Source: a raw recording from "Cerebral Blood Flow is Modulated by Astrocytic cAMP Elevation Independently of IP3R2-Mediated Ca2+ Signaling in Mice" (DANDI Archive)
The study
The authors ask whether a rise in astrocyte cAMP changes brain vessel diameter, and whether this needs calcium release through the IP3 receptor type 2 (IP3R2). bPAC, a bacterial enzyme that makes cAMP under blue light, was expressed in mouse cortical astrocytes by AAV.

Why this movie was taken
It is one of many recordings comparing IP3R2 wild-type and knockout mice; it was not chosen for what it shows. This is an awake wild-type female, 18 weeks, with bPAC in astrocytes. Somatosensory cortex is seen from above with a one-photon macroscope. Pink Flamindo in astrocytes brightens as cAMP rises; vessels are dark and single cells are not resolved. Left: fluorescence. Right: smoothed change from the first 18 s (mid-grey none, white brighter, black dimmer; -12% to +12%). Blue light is on from 18.9 to 19.9 s; an even flash then is light leaking into the camera. The clip is an excerpt, 0 to 119.2 s, 150 frames about 0.8 s apart, each averaging 4 raw frames. Blood volume, movement and bleaching also alter brightness; motion and bleaching are uncorrected. Scale not recorded; the picture may be rotated or mirrored.

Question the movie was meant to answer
Does the astrocyte cAMP signal, or the appearance of the vessels, change after the blue-light pulse, and if so when, where and for how long?

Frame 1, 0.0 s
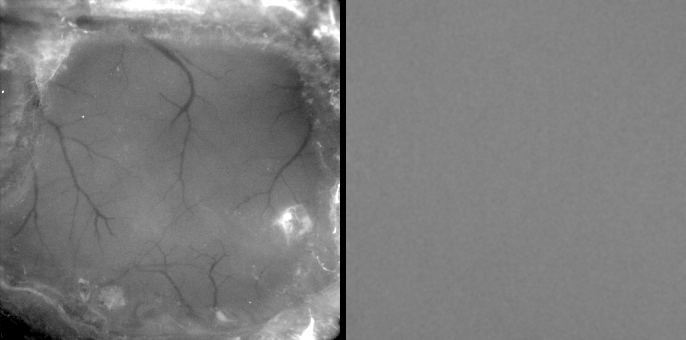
Astrocytes in this awake mouse's somatosensory cortex are at their resting cAMP level, before any blue light. They tile the grey matter and wrap their endfeet around penetrating arterioles and capillaries, placing them between neurons and blood supply. Their cAMP normally reflects a balance between adenylyl cyclases, driven for instance by noradrenaline acting on beta receptors, and phosphodiesterases that break it down. bPAC bypasses the receptors: blue light should make it convert ATP to cAMP inside astrocytes alone. From there cAMP could act through PKA or Epac, alter metabolism, or recruit calcium release through IP3R2, which is intact in this wild-type animal. Whether any of these routes changes vessel diameter is what the study asks.

Pink Flamindo gives a diffuse glow pooled from many astrocytes, and branching surface vessels cross it as dark trees because haemoglobin absorbs light. Arteries and veins cannot be told apart with confidence here. The very bright tissue around the window and the patch near its edge are probably not a cAMP signal, perhaps autofluorescent membrane or scar. The change map is almost uniformly neutral, so cortex is close to its own baseline. Because blood absorbs, later dimming could mean less cAMP or more blood.

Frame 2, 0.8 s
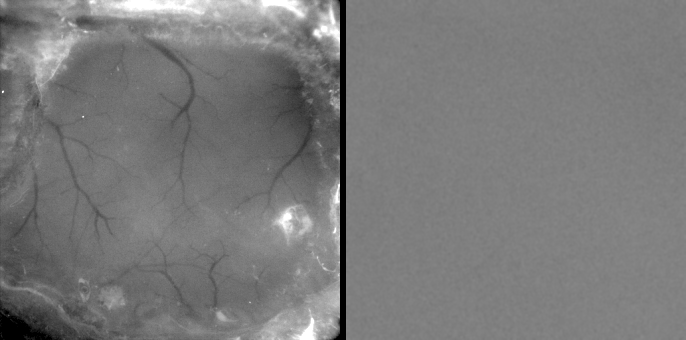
Astrocytes and vessels did not visibly change over this 0.8 s. Pink Flamindo signal across the cortex stays at its own baseline, and the surface vessels keep the same course and apparent width, so astrocytic cAMP is presumably still held steady by cyclase and phosphodiesterase activity, with bPAC not yet driven by blue light.

The change map is perhaps a trace darker than before, evenly over both cortex and the non-cortical border. A shift that small and that uniform does not look like astrocyte signalling or a local change in blood volume, which should differ between tissue, vessels and border; slight bleaching or lamp drift would explain it more simply. It gives a first idea of how quiet the preparation is at rest, although spontaneous vasomotion and arousal-linked changes in an awake mouse typically take several seconds, so two frames cannot rule them out.

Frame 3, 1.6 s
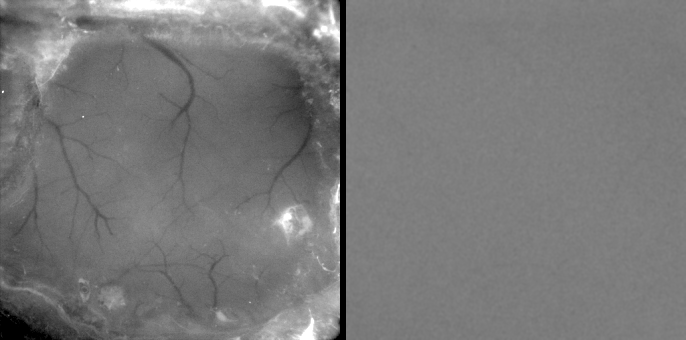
Astrocytes remain at rest, and neither their Pink Flamindo signal nor the surface vessels visibly changed: cortex stays close to its baseline, and the branching trunks keep their course and width. The change map is at most a trace darker again, without following vessels or the cortical edge, so slow bleaching or lamp drift still explains it better than falling cAMP or incoming blood.

There is also no sign that imaging itself is driving bPAC. Its flavin absorbs blue light, whereas Pink Flamindo is normally excited with green to yellow light, which should leave the enzyme almost idle. A brightening over these first frames would have argued against that, but 1.6 s is too short to exclude slow cAMP accumulation, and any activation before the recording would already be part of the baseline.

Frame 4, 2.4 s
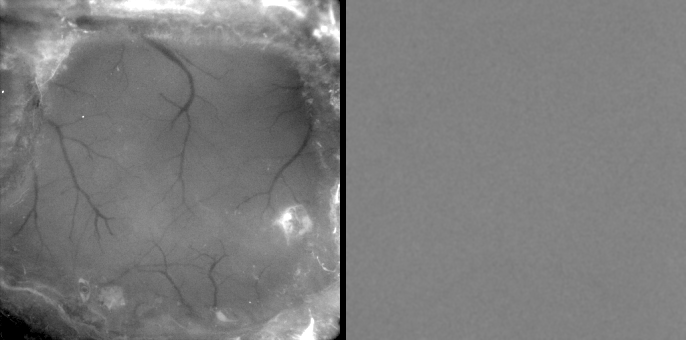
Astrocytes and vessels are still at rest. Pink Flamindo signal in the cortex stays near its baseline and the surface vessels keep their width and branching, so there is no sign yet of cAMP rising or of blood volume shifting.

The faint dimming of the first frames has now reversed, with the change map a trace lighter over cortex and border alike. This corrects my earlier preference for bleaching, because bleaching would not recover within 0.8 s; fluctuation in lamp output is the simpler reading. Astrocytic cAMP is also an unlikely cause, since a real rise should favour labelled cortex over the surrounding tissue, and a fall in blood volume should stand out along the vessels. Even shifts of this size are therefore best treated as the noise floor against which any response to the blue light must be judged.

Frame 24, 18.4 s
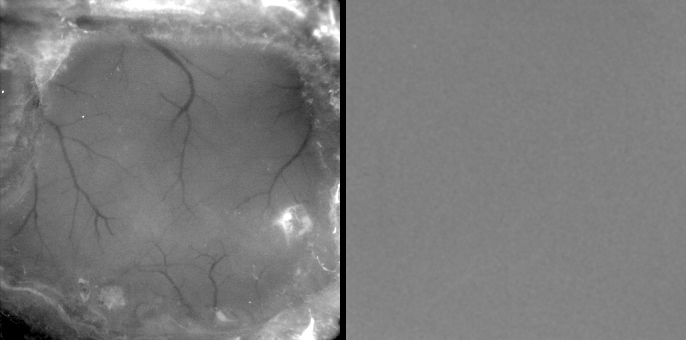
Astrocytes reach the blue-light pulse, due about half a second from now, still at resting cAMP. Pink Flamindo signal across the cortex matches its level 16 s earlier, and the surface vessels keep the same course and apparent width, with no dimming along them to suggest added blood. The faint, even shifts between neighbouring moments remain within the noise floor described before.

Because the map is referenced to these same 18 s, neutral grey is partly built in, but a steady cAMP climb would have left the start darker and the end brighter than average. No such ramp appears, which strengthens the case that imaging light is not progressively driving bPAC, and also argues against marked bleaching. Cyclase and phosphodiesterase activity are therefore probably balanced, although a constant, slightly raised cAMP level would look identical. Small diameter changes in penetrating arterioles would not be resolved here.

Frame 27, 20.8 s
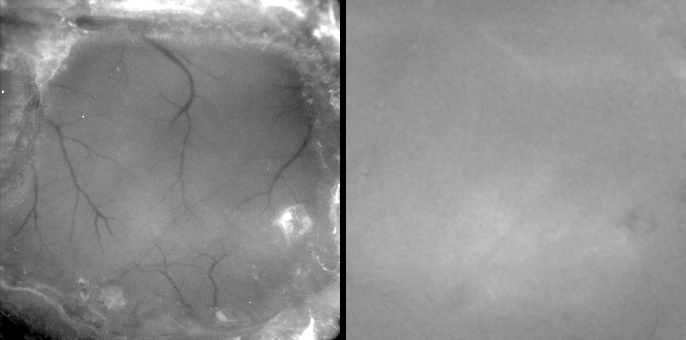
Astrocytes have probably begun accumulating cAMP. About a second after the blue light went off, Pink Flamindo stands about 5% above baseline in a broad patch in the lower central cortex, where resting fluorescence was also high, and about 2% in cortex farther up. Light leak caused the whole-field flash and probably much of the brightness just after it: the steep drop since then is similar in cortex and over most of the border, so it is not cAMP being cleared. The patchy remainder fits bPAC. In hippocampal neurons, cAMP-gated currents driven by bPAC peaked about 1.2 s after a brief flash and halved over some 10 s (PMC8522238). Local differences perhaps reflect expression or light dose. The presumed scar brightens clearly less than the cortex beside it, as expected if it lacks sensor and only passes on scattered light.

Blue light can also transiently photoswitch mApple-based indicators (PMC4846379), the family Pink Flamindo belongs to, although it brightened HeLa cells with the sensor alone only a little (PMC5544736). Persistence or growth will be the test. Surface vessels show no clear width change. The upper large central trunk is slightly brighter than its surroundings without any measurable sideways shift of the brain, so its blood may already be changing.

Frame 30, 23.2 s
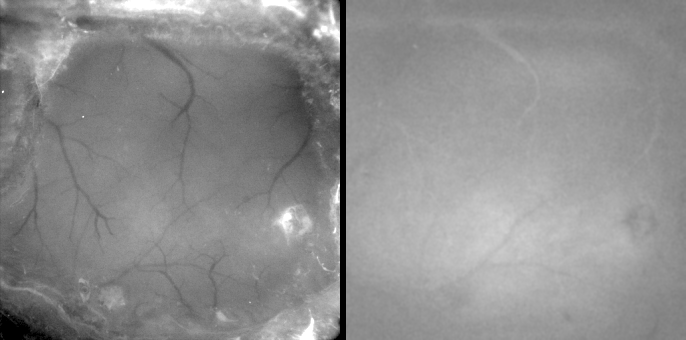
Astrocytes keep accumulating cAMP while the vessels respond. Overall brightness dips slightly to 21.6 s, but the border dips too, so this is not cAMP falling. The lower central patch holds its excess of about 4.5% over the border and then raises it to about 5.5% by 23.2 s. Growth more than 3 s after the light went off favours real cAMP over light leak or sensor photoswitching, which should fade.

The vessels split into two classes. A diagonal vessel and a crossing branch near the patch darken from 21.6 s and become visible in the raw image, as expected if arteries dilate and hold more absorbing blood. The large dark trunks, probably veins, brighten at the same moments, most at 22.4 s, by less than 1% and without clear widening or narrowing. Better oxygenated blood could do this, as could less venous blood: in awake mice, large draining veins lose haemoglobin at the start of running, before cortical vessels fill (PMC11931294).

The cause remains open. Astrocytic cAMP could relax arteries, but onset within seconds also fits a startle or movement at the flash, or blue light acting directly on arterial muscle, which dilates arterioles and spares veins in mice without any light-sensitive protein (PMC5290324).

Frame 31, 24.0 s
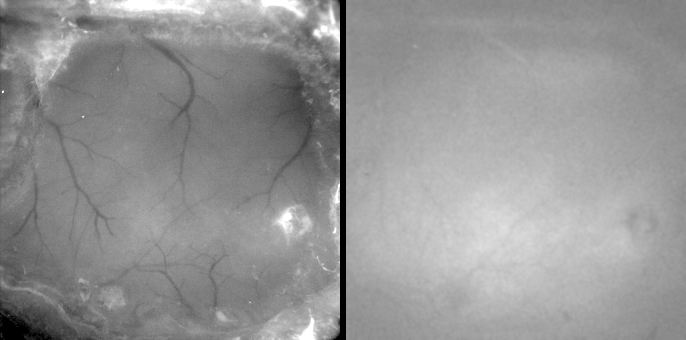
The vessels begin to return toward baseline while the astrocytes' Pink Flamindo signal stays high and perhaps still rises. The diagonal, presumably arterial vessel and its crossing branch lose roughly 40% of their extra darkness within 0.8 s and fade in the raw image, while the brightened large trunks, presumably veins, also drop back, leaving only a trace along the upper central one. The first vessel response was therefore brief, about 2 to 3 s, and has parted from the cAMP signal. That weakens the idea that vessels follow the astrocytic cAMP level, though they could respond to its onset. A short arousal response to the flash could do this, with arterial filling and venous blood shifting together. The brain does not shift sideways measurably, but a brief change of focus is not excluded.

The cortex brightens most in and around the same lower central patch, while the presumed scar stays comparatively dark, as expected for cAMP accumulating in sensor-bearing astrocytes. Most of this step, however, is shared with the border, and some may come from absorbing blood leaving small vessels. The patch gains only about 0.4% on the border, so real cAMP growth in this step is small.

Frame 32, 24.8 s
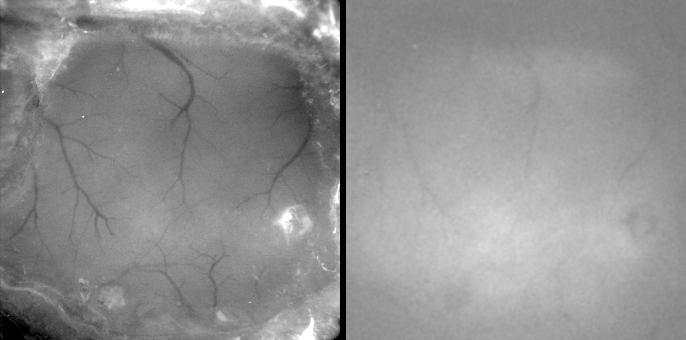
The large trunks, presumably veins, now swing past their earlier brightening. The central trunk and those on either side all turn slightly darker than the surrounding cortex, while the presumed artery and its branch leave almost no trace. Three distant trunks shifting together, without paired bright and dark edges, weakens the brain-movement explanation I left open at 24.0 s. Oxygen-rich blood may have been replaced by more deoxygenated blood, or the veins may be filling slightly after the arterial change. The trunks look darker than nearby tissue rather than clearly below baseline, so part of the contrast could simply be sensor-bearing astrocytes brightening more than vessels without sensor.

Astrocytic cAMP is probably still raised: the lower central patch stays bright nearly 5 s after the light went off. It did not clearly grow further, however, so the steep step at 24.0 s was probably partly blood volume or flicker. Persistence argues against light leak, but slow sensor photoswitching is not excluded.

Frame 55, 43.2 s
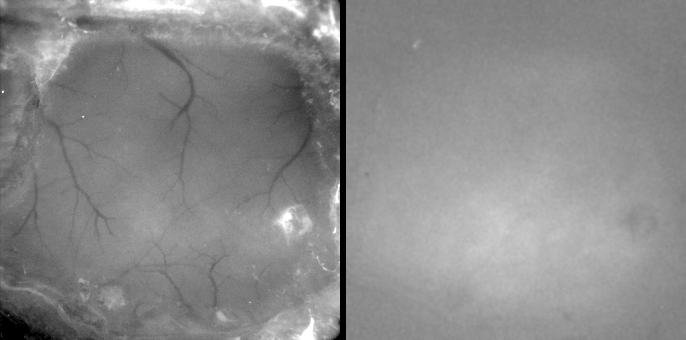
Astrocytes are probably still holding cAMP well above rest more than 23 s after the light went off, but clearance has begun. Pink Flamindo in the lower central patch stood about 6% above the border from 25.6 s into the mid-thirties, then started to fall near 37 s, and has lost about a seventh of that excess by 43.2 s. The presumed scar remains relatively dark within it. So long a plateau makes slow sensor photoswitching less likely, though it does not exclude it. With bPAC's activity largely decayed by now, as measured in other cells, phosphodiesterases are probably outpacing synthesis. Cortex farther from the patch has lost proportionally more, perhaps because less cAMP was made there.

The presumed veins stay slightly darker than nearby cortex until about 36 s, by 0.1 to 0.3% on average. They may hold more or less oxygenated blood, or may simply lag behind the brightening tissue around them. At 39.2 s the trunks brighten again while the presumed artery and its branch darken, a weaker version of the change after the flash, without a new pulse. Brightness along the window border jumps about 1.6 s earlier, which may mark a body movement. Part of the first vascular response could therefore be ordinary arousal-linked fluctuation. No sustained width change is seen, and small penetrating arterioles remain unresolved.

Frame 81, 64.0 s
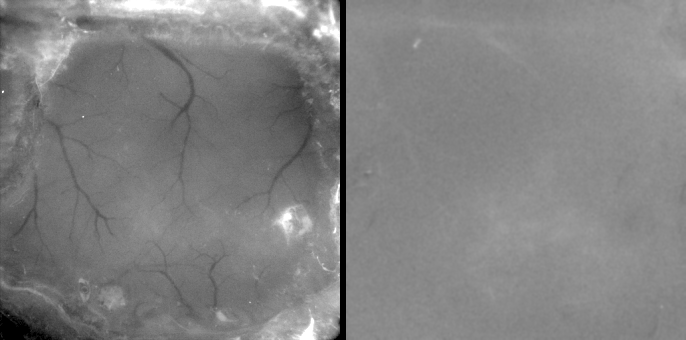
Astrocytes have probably cleared most of their extra cAMP. Pink Flamindo in the lower patch fell to half its peak excess at about 56 s and has now reached roughly a quarter, with the left side lower than the right. Most of the fall was over by 61.6 s, and the last 2.4 s are nearly flat. A simple reading is that bPAC activity faded in the dark and phosphodiesterases then removed cAMP faster than it was made. The remnant could mark where bPAC expression or light dose was greater, or where clearance is slower.

The dimming is concentrated where the signal had risen, while the tissue border dims far less, so lamp drift or bleaching alone fits poorly. Extra blood in unresolved capillaries could contribute.

Surface vessels show no sustained change, but at 48.0 s the presumed veins brighten while the presumed artery and its branch darken, again about 2 s after the window border brightens unevenly. Body movement and whisking are known to drive such blood-volume changes in awake mice (PMC8802326), so spontaneous arousal or movement is a likely cause, although behaviour is not recorded here. At 63.2 s the border and the trunks brighten together once more.

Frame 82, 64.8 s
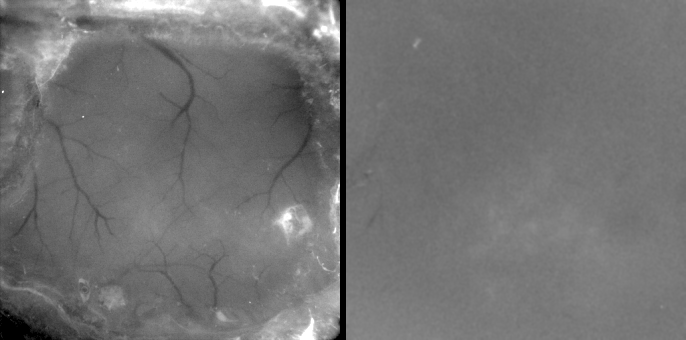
Cortical blood volume probably rises abruptly, while astrocytic cAMP probably changes little. Pink Flamindo signal drops by about 2% across the cortex within 0.8 s, nearly twice the largest flicker step seen before the pulse. The drop is uneven in a way that flicker at rest was not: the left border and lower corners dim clearly less than cortex, though the upper border dims as much. Incoming blood absorbing light in small, unresolved vessels would do this. The presumed artery and its branch have begun to darken faintly, and the uneven brightening of the window border over the preceding 1.6 s may mark a movement or arousal that triggered it. Lamp output could still contribute, because some border dims too. Phosphodiesterases would need longer to clear that much cAMP.

The lower central patch keeps its faint excess over neighbouring cortex, about 1.5%, so a small cAMP remnant probably persists more than 44 s after the light went off, although locally less blood could look similar. Because blood and lamp can move the shared level this much, the patch's contrast with its surroundings is a safer measure than absolute brightness.

Surface vessels keep their apparent width.

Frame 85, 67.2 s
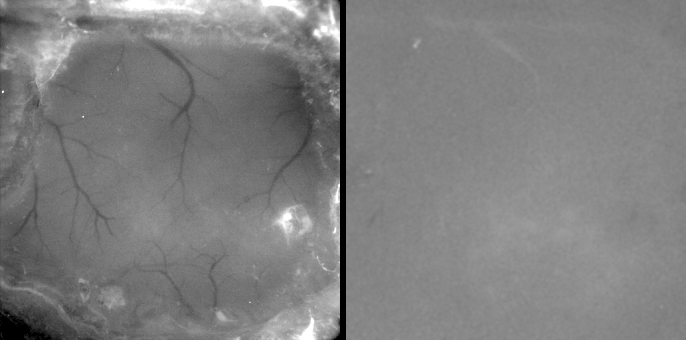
Arteries and veins have probably just gone through a brief, spontaneous blood-flow response about 46 s after the blue light. At 65.6 s the presumed artery and its branch darken until they show in the raw image, while the central trunk and those on either side brighten together. By 67.2 s the artery has recovered and mainly the upper central trunk and the right one remain a little bright. Arterial filling with less, or better oxygenated, venous blood fits this, probably set off by movement or arousal. The tissue edge above the trunk also brightens, so a slight change of focus may contribute, but the brain does not shift sideways measurably, and no trunk clearly changes width.

The same paired pattern, almost as strong as at 23.2 s, occurs here without a new pulse, so the first vascular response need not have required cAMP. Astrocytic cAMP probably changes little meanwhile. Pink Flamindo regains about 2% across the cortex and less over most of the border, reversing the step at 64.8 s over 2 to 3 s as blood leaving the tissue would, while the lower patch keeps its faint excess.

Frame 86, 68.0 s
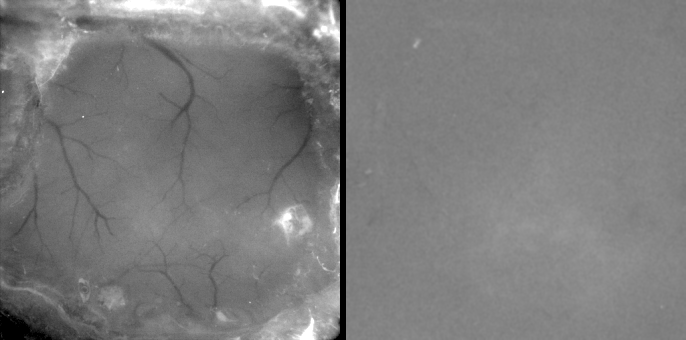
The large trunks, presumably veins, are nearly back at their baseline appearance. The bright trace along the upper central trunk is gone within 0.8 s, and the tissue edge above it returns to neutral at the same time, while the presumed artery stays at its resting darkness. The whole vascular episode therefore lasted about 3 s, much like the one after the flash. The brain shows no measurable sideways shift through it, and opposite changes in two vessel classes are hard to produce by movement, so a short arousal-linked change in blood remains the better reading. Dural vessels in the tissue edge might share in it, and a small change of focus is not excluded.

Astrocytic cAMP did not visibly change. Pink Flamindo keeps its faint excess in the lower patch, about 48 s after the light went off, consistent with a small remnant being cleared slowly, although locally less blood would look similar. The surface vessels keep their width, so no sustained dilation or constriction accompanies it.

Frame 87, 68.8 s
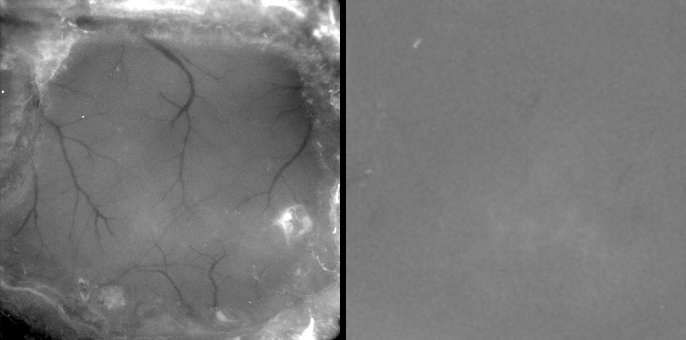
Astrocytic cAMP did not visibly change over this 0.8 s. Pink Flamindo dims slightly, but evenly across cortex and border, as a change in lamp output would produce; clearance by phosphodiesterases should be confined to sensor-bearing tissue. The lower patch keeps its faint excess over neighbouring cortex almost 49 s after the light went off, so a small cAMP remnant probably persists, although locally less blood could look similar.

The presumed veins show only a hint of darkening, at the fork of the central trunk and along the trunk toward the presumed scar, with no change in width in the raw image. Slightly more, or less oxygenated, venous blood could cause this, as could a small brain shift. Traces this weak have come and gone within a second before, so I would not count them as a vascular response.

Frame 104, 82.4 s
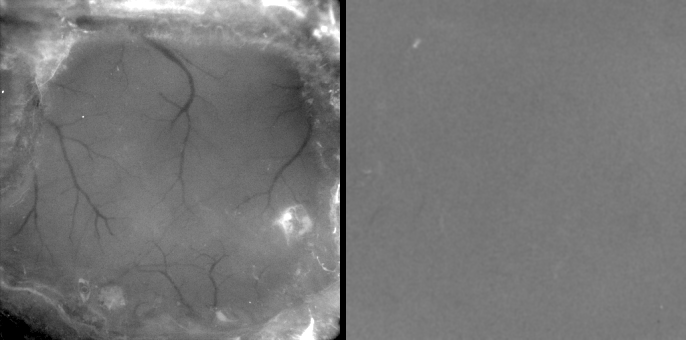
Astrocytes have probably brought cAMP back close to its resting level, about a minute after the blue light. The faint excess of Pink Flamindo signal in the lower patch, still present at 68.8 s, shrinks through the seventies, has disappeared by 80.0 s and stays absent to 82.4 s, so patch and surrounding cortex now match. Because this contrast is lost while the overall level only flickers and sinks by somewhat under 1% over cortex and border alike, lamp output or bleaching cannot explain it. Continued phosphodiesterase clearance, with little bPAC activity left, fits best, though slightly more blood in unresolved capillaries could hide a small remnant.

Rest is judged only within the sensor's sensitivity: a small cAMP excess could escape detection, and downstream effects such as PKA phosphorylation could outlast the signal. The large trunks keep their baseline width and darkness. The terminal fork of one presumed vein stays about 0.2% brighter than before the pulse, perhaps from slightly less blood or slow settling of the tissue, too little to count as constriction. The disappearance of the cAMP signal therefore has no clear counterpart in the large vessels.

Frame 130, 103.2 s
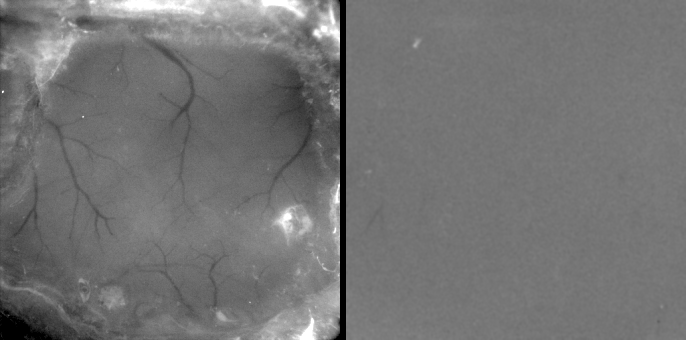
Astrocytes appear settled at their resting cAMP level, about 83 s after the blue light. The lower patch still matches the surrounding cortex in Pink Flamindo signal, as it did at 82.4 s, so its earlier loss of contrast was not a brief dip caused by passing blood. That strengthens the case for completed phosphodiesterase clearance, with bPAC back to low dark activity. The patch shows neither a second rise nor a clear undershoot. PKA can activate some phosphodiesterases in other cells, but any such feedback here did not push cAMP visibly below rest. The small overall flicker again covers cortex and border alike, as lamp output would.

The large vessels keep their baseline width and darkness, so no delayed, sustained dilation or constriction follows the cAMP signal. At 97.6 s the central trunk briefly brightens while the presumed arterial branch darkens, a weak return of the paired pattern long after cAMP has settled. Faint traces along the terminal fork of one presumed vein persist from earlier, perhaps from slightly less blood or slow settling of the tissue. Penetrating arterioles remain unresolved, so their diameter could still have changed.

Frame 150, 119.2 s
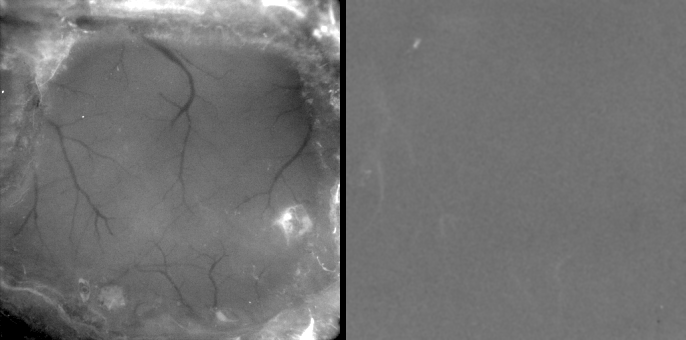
Astrocytes end the recording apparently at resting cAMP, about 99 s after the blue light. Pink Flamindo in the lower patch still matches the surrounding cortex, with no second rise, so a single bPAC activation left no cAMP excess this sensor can show. The overall level has sunk slightly more than 1% below its start over cortex and border alike, fitting slow bleaching or lamp drift.

The vessels near one window edge brighten faintly at 119.2 s, while the central trunk stays neutral and no clear width change follows. The terminal fork of one presumed vein remains about 0.2% brighter than before the pulse. Just before, the tissue edge above the central trunk brightened. Slightly less blood or a small change of focus could cause these traces; the brain has drifted too little sideways for movement in the plane to be an obvious cause.

Across the movie, a probable cAMP rise lasting tens of seconds accompanied only a vascular change of about 3 s just after the flash, without sustained surface dilation. Similar, weaker vascular changes at 39.2, 48.0, 65.6 and 97.6 s came without a pulse. A single wild-type trial without a light-only control cannot show whether cAMP caused the first one or whether IP3R2 was involved.

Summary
Cortical astrocytes set their cAMP by balancing its synthesis against phosphodiesterase breakdown, and bPAC adds a light-driven source. Until 18.4 s Pink Flamindo and the vessels stayed at baseline apart from flicker. After the pulse and its light leak (19 to about 20 s), the lower central cortex was already about 4.5% above the border at 20.8 s, roughly three quarters of its final excess. It climbed to about 6% by 24 to 26 s and held there into the mid-thirties. A brief dip at 21.6 s also affected the border and was not cAMP. The excess began to fall near 37 s, was halved at about 56 s, left a faint remnant at 68.8 s and was gone by about 80 s, as expected if bPAC activity decayed and phosphodiesterases cleared the cAMP. From 21.6 to 23.2 s presumed arteries darkened and presumed veins brightened, largely reversing by 24.8 s. The same paired change returned more weakly at 39.2, 48.0, 65.6 and 97.6 s without a pulse. At 64.8 s the cortex dimmed by about 2% and recovered within 2 to 3 s, probably extra blood belonging to the third of these. Astrocytes ended near rest; the overall dimming of about 1% by 119.2 s includes the border, so it probably reflects bleaching or lamp drift.

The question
The movie answers this partly. The astrocyte cAMP signal probably rises after the pulse, broadly across cortex and most in the lower central part. It is above light leak by 20.8 s, peaks from about 25 to 36 s, is still raised at 43.2 s, is faint at 68.8 s and is absent by about 80 s. The surface vessels change briefly, clearest at 22.4 to 23.2 s: a diagonal vessel and its branch darken while large trunks brighten, by less than 1% and for about 3 s. No sustained width change is seen at 43.2, 68.0 or 119.2 s. The vascular change is the largest of its kind here but not unique to the pulse. In a second recording of the same mouse the cAMP signal repeats, whereas the presumed artery darkens for only about a second and the trunks do not brighten. Blood volume and sensor photoswitching may shape the signal, penetrating arterioles are unresolved, and trials without a light-only control cannot establish cause or IP3R2 dependence.

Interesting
First, presumed arteries and veins changed in opposite directions within 3 s of the pulse, and again several times without one, with uneven border brightening about 2 s before the arterial darkening on at least two occasions. Movement or arousal is the simplest shared cause, since body motion drives such changes in awake mice (PMC8802326) and large veins lose blood at the start of running (PMC11931294). A direct light effect on arterioles (PMC5290324) or cAMP could add to the first. Confidence is moderate that the pattern is vascular and low for its cause after the pulse. Sensor-only mice given the same light, with two-photon diameter, pupil and movement recording, would separate these.

Second, the lower central cortex responded most, and its left side faded earlier than its right by 64.0 s. Expression, light dose or local phosphodiesterase activity may differ. The pattern is clear, but its cause is not. Mapping bPAC and sensor histologically, moving the light spot and applying a phosphodiesterase inhibitor would test this.

Third, the Pink Flamindo signal outlasted the first vascular change by tens of seconds. Vessels may respond to the onset of cAMP, or not to cAMP at all, and arterioles may dilate unseen. Confidence in the mismatch at the surface is moderate. Graded pulses with arteriole imaging, sensor-only controls and a second cAMP sensor would test this.

